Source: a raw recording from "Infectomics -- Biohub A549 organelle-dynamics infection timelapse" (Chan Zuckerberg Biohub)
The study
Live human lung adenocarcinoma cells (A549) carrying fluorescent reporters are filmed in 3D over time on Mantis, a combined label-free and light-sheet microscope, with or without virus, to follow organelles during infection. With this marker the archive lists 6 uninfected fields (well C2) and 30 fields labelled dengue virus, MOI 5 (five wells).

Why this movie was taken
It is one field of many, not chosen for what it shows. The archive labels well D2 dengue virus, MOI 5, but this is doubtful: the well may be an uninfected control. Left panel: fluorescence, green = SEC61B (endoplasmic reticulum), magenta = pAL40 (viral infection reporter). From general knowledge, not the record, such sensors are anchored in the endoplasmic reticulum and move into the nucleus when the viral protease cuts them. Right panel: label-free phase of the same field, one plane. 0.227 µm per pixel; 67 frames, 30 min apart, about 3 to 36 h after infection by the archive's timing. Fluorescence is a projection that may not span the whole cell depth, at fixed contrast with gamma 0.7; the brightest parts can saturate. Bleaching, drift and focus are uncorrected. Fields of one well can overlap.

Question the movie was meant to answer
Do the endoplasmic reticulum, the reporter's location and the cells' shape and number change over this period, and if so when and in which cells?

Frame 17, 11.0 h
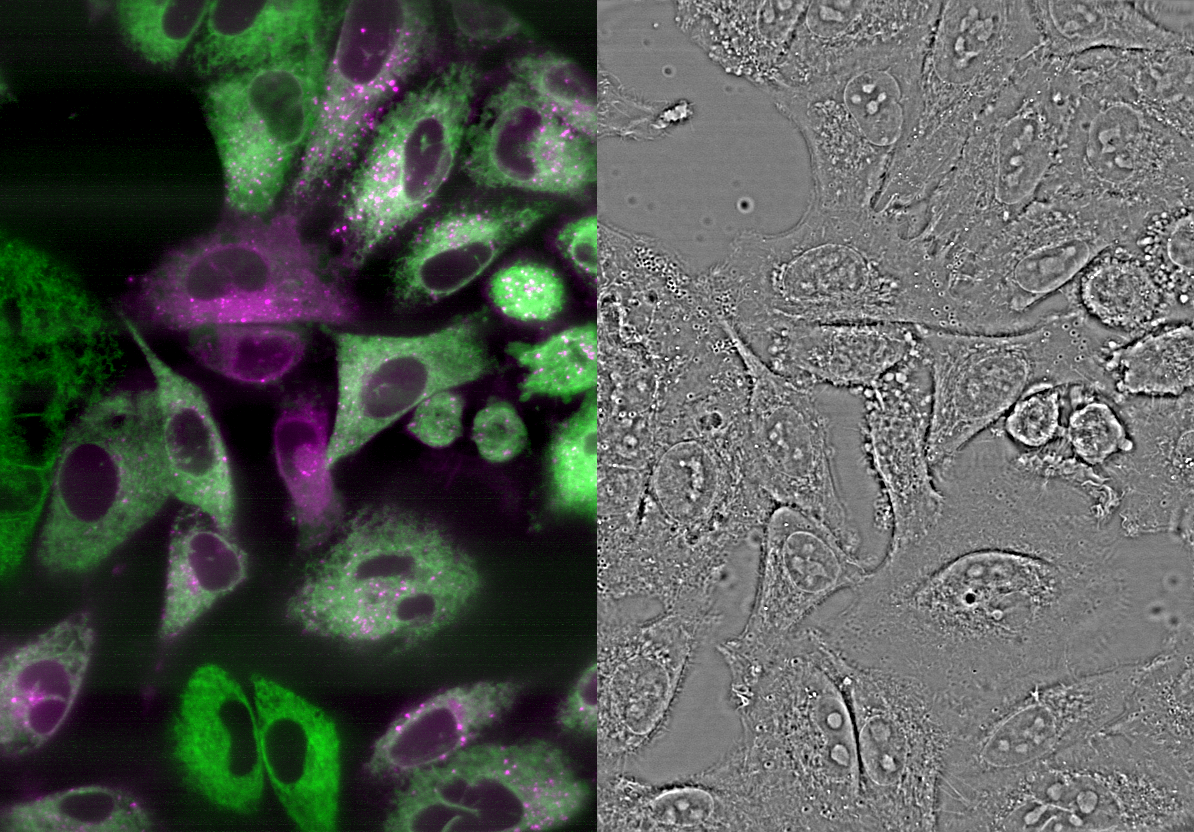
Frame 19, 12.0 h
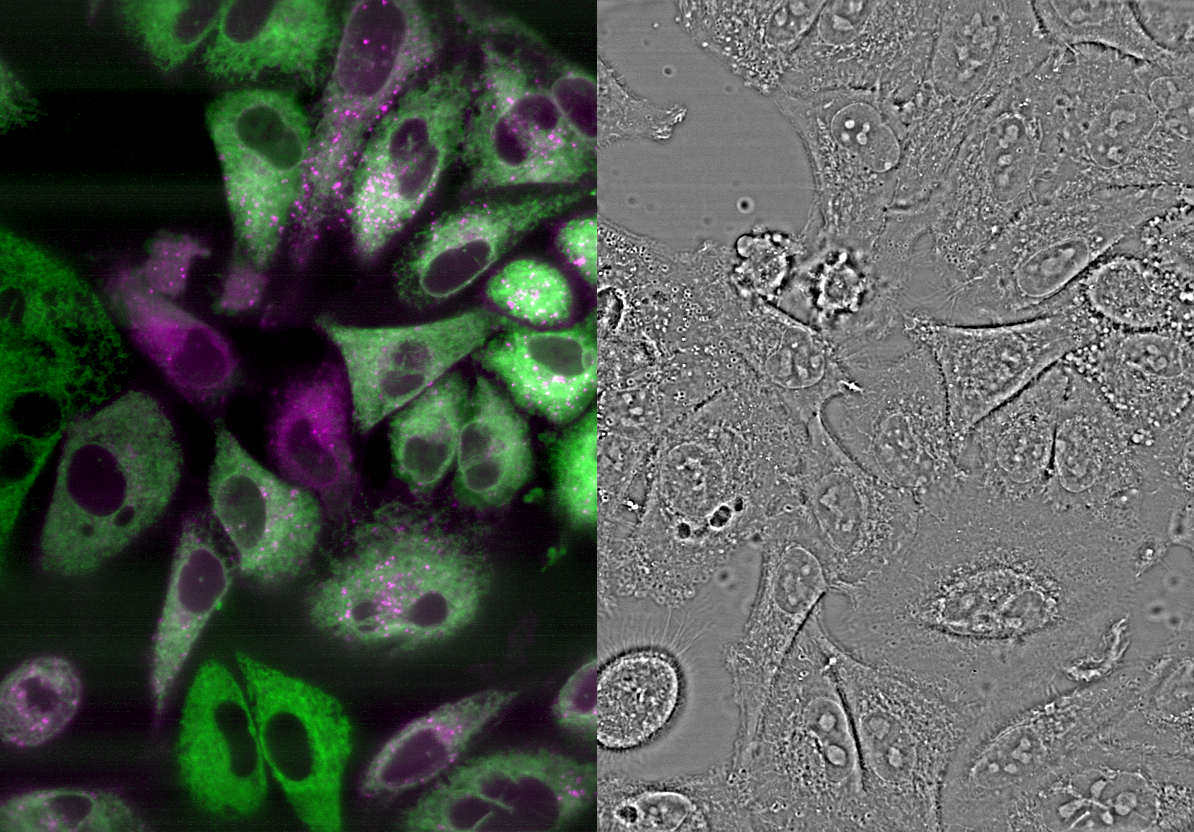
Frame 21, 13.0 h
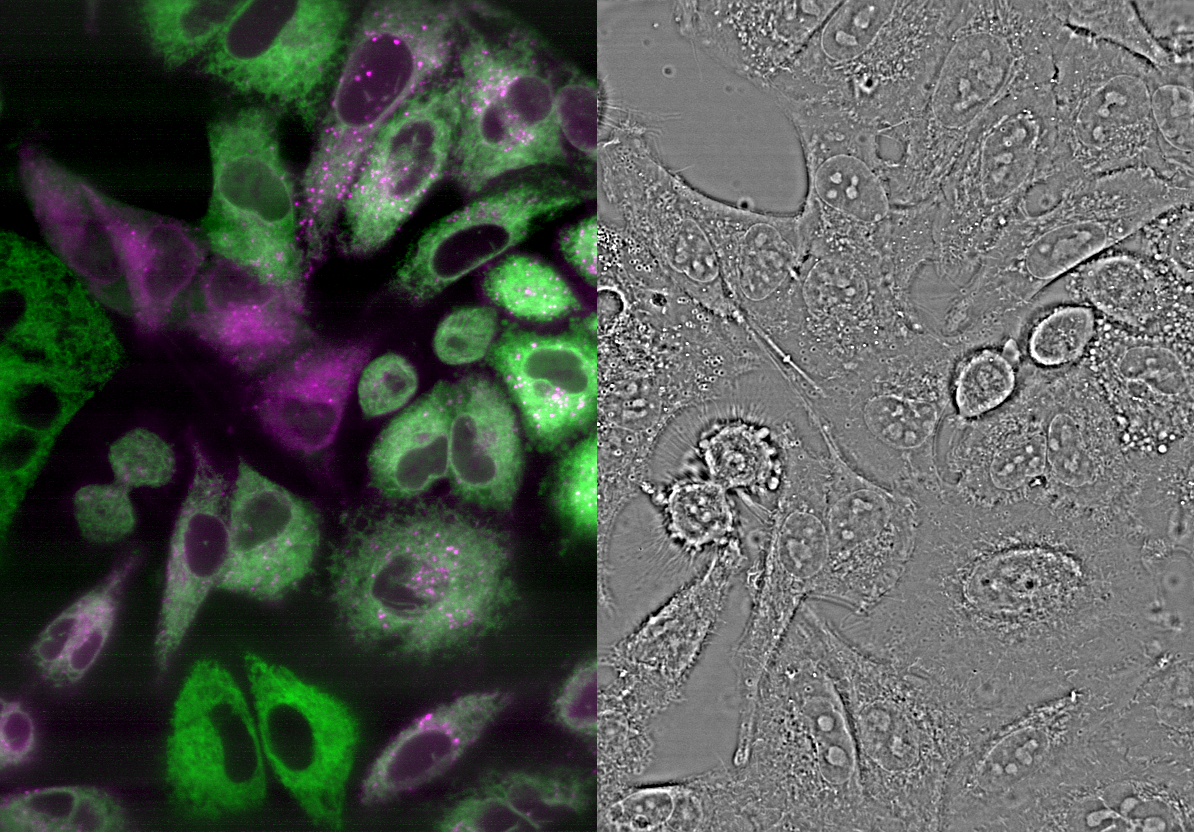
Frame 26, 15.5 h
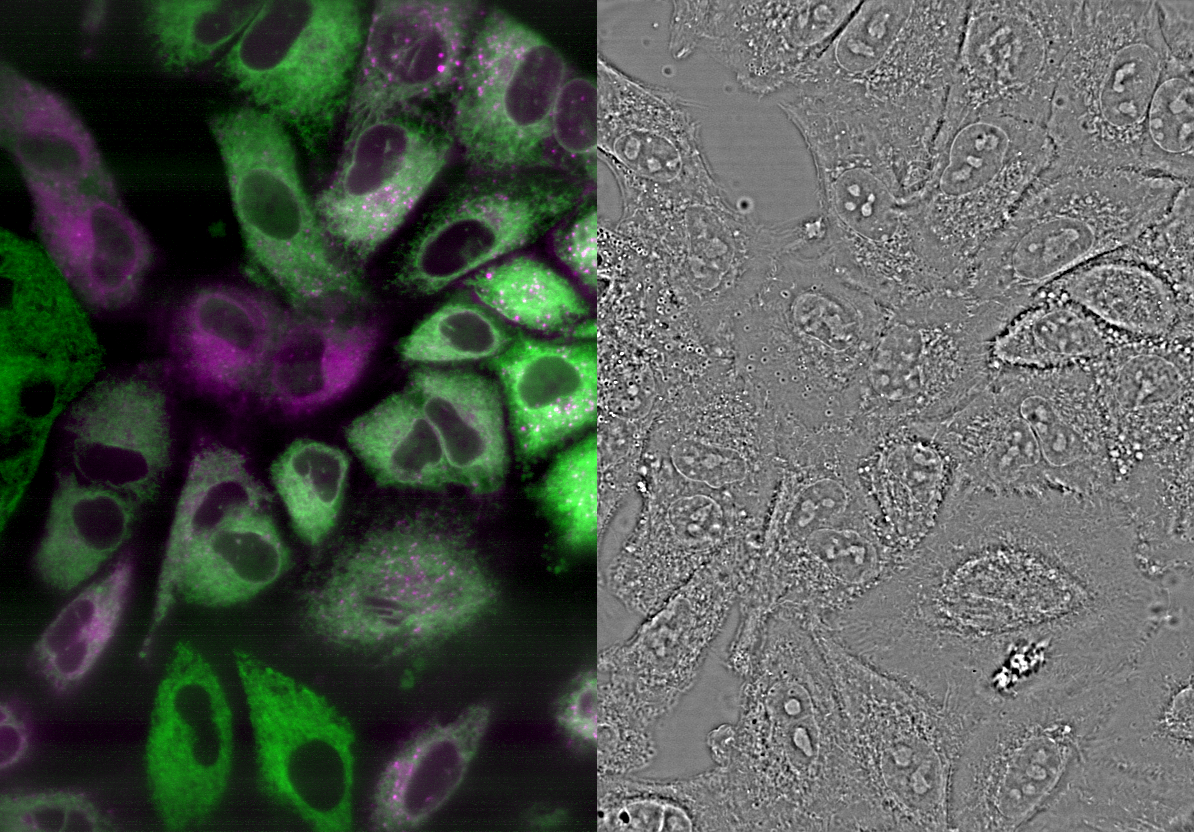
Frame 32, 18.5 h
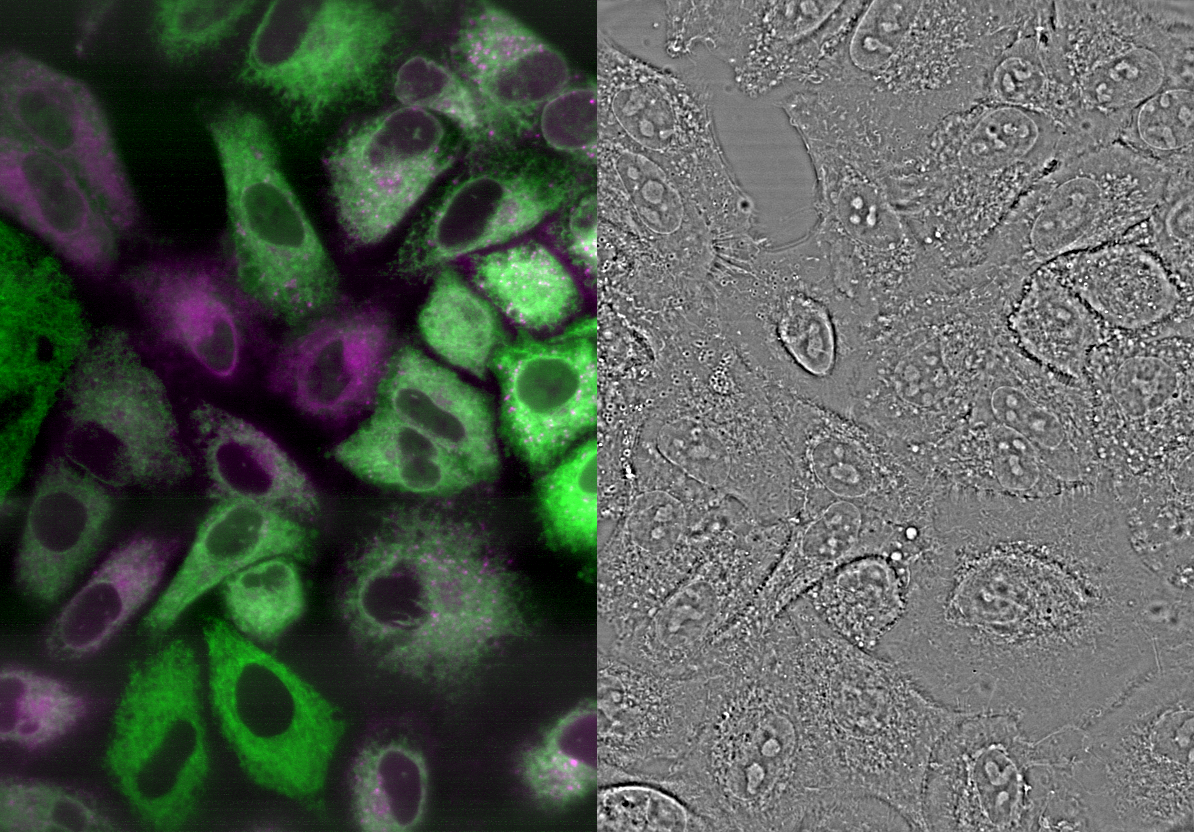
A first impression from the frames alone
Mitotic cells leave a tethered pAL40-rich bead at the old tail tip, and a daughter reoccupies that spot. Seen: at 10.5 h, as the tailed pAL40 cell rounds, a small body brighter in pAL40 than the cell stays where its tail ended; phase shows a refractile blob there. At 11.0 h one daughter covers that position. At 32.0 h a teardrop-shaped mitotic cell carries a bright pAL40 bead on a thin stalk, and by 33.0 h the bead is no longer evident and one daughter has spread toward its site. Known: retraction fibres preserve a record of adhesion that can orient the spindle and guide re-spreading. Inference: a pinned tail tip keeps cytoplasm or membrane, then is reabsorbed as one daughter returns along the tether. The earlier notes do not describe these beads. Two cases only, and reabsorption itself is not resolved.

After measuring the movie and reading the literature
Dividing cells leave, then cover, a tethered bead
In 4 of about 35 divisions counted, a lung cancer cell that rounded up to divide left a small bead within its old footprint, and in all 4 a daughter covered the spot within about an hour; a daughter was seen joined to the bead in only one.

Bead transfer into a daughter and guidance of re-spreading by the bead are not proved here: the signal could not be balanced, no matched bead-free tails were scored, and one of four division axes lies 52° off the bead.

An adherent cell rounding up to divide usually stays anchored by retraction fibres, and its daughters spread back into the mother's footprint (known; PMC7614879). The first reader saw two cells leave a pAL40-bright bead at such an anchor, with a daughter later over the spot.

The beads are real. At 10.5 h a 2.2 µm spindle-shaped body lies on a refractile strand along the edge of the rounded cell's footprint, about four times brighter in pAL40 than the cell. It is some 22 µm short of the former tail tip, so 'at the old tail tip' fails for this case. At 32.0 h a 3.9 µm bead sits on a stalk from a teardrop-shaped mitotic cell. At 32.5 h it is nearer, broader, half as bright, and joined to the upper daughter by a short neck in phase; by 33.0 h it is gone. The first reader missed this intermediate, the best evidence for reabsorption, but it is one event.

I counted about 35 divisions in five movies. A bead or swelling appeared in 4: three of about 16 here and one of about five in well C4, where the stalked bead moved inward and was then covered by a daughter. None appeared in about 14 divisions in D3, D4 and the uninfected C2 field, the last with one division. In all four events a daughter covered the site, which footprint memory alone predicts. Sampling each half hour can miss beads.

Composition is mixed. Two of three beads measured are richer in pAL40 relative to SEC61B than their cell; in case 2 the tail already was before mitosis. Case 1's bead matches its cell body but not the tail there beforehand. In case 2 the daughters differed in pAL40 while the bead was still outside, so the bead did not create that inequality. Projection and thickness may exaggerate bead brightness but cannot create a body that phase also shows.

For these events the best explanation is a protrusion that fails to retract fully, swells, and is probably taken back. A released, migrasome-like vesicle remains possible, mostly for case 1. Nothing points to a viral cause. The record has no paper. Radial glial fibres form varicosities in mitosis and re-expand with one daughter (PMC5290330), so this is a new case of a known kind. Minute-scale imaging with a membrane marker would settle reabsorption.

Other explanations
(1) Unconnected debris: about 5%. Against: stalk or strand in phase, appearance at rounding in 4 of 4. For: the case 1 bead is seen in one frame only.
(2) Migrasome-like or severed retraction-fibre vesicle, not reabsorbed: about 10-15%, highest for case 1. For: size range and position; such swellings can also form and shrink back (PMC9950420); the case 2 bead lost half its integrated signal by 32.5 h without a provable matching gain in a daughter. Against: the neck at 32.5 h; inward movement; loss as a daughter arrives.
(3) Tip of a neighbouring cell: under 5%. Case 1 neighbour green/red 1.12 against 0.18 in the bead.
(4) Mitotic bleb: about 5%. The two first-reader beads lie about 25 and 37 µm from the cell centre on a stalk or strand; blebs sit on the surface.
(5) Re-spreading over the bead is only the daughters' usual return to the mother's footprint: not excluded and the default. The 4 of 4 coverage has no matched control, so guidance by the bead is not shown.

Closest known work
Nearest opened: PMC5290330. Human radial glia keep the basal fibre through mitosis; it thins with intermittent varicosities as contents stream to the soma, re-expands after cytokinesis and is retained by one daughter. Same: swellings on a retained process, later one daughter's. Differs: tissue progenitors with a lasting fibre; here A549 in 2D. Left as new: only the example in A549 with an ER marker and the pAL40-shifted composition of two beads.
PMC7614879 (opened): daughters re-spread along retraction fibres into the mother's footprint; oncogenic Ras severs fibres. Differs: MCF10A; no filled bead in the passages read.
PMC7619237 (opened): isomorphic divisions keep interphase protrusions and can split contents unequally. Differs: elongated endothelial and other cells; no bead on a stalk in the passages read.
PMC9950420 (opened): swellings on retraction fibres grow into migrasomes or shrink back. Differs: migrating, not dividing, cells.
PMC4872764 (opened): elongated mitosis in 3D; it mentions 3T3 cells that keep long protrusions, and cites Cramer & Mitchison 1997, 'rearward flow of nodules during mitotic cell rounding' (title only, not opened; possibly nearer than any paper opened).

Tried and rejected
A dark-ring phase detector gave many false hits (debris, vacuolated and dying cells) and missed at least two divisions in the main movie (frames 19 and 21, added by eye, no bead). Integrated pAL40 could not be balanced. A maximum-signal trace at the C4 bead failed because other cells entered the window; a tighter measurement worked. My first statement that alignment of division with the bead supports the idea was narrowed after the C4 axis came out 52° off. My first statement that pAL40 enrichment is nothing special was withdrawn after the C4 ratio. A search for migrasomes in mitosis was refused, quota used, so that literature is less covered.

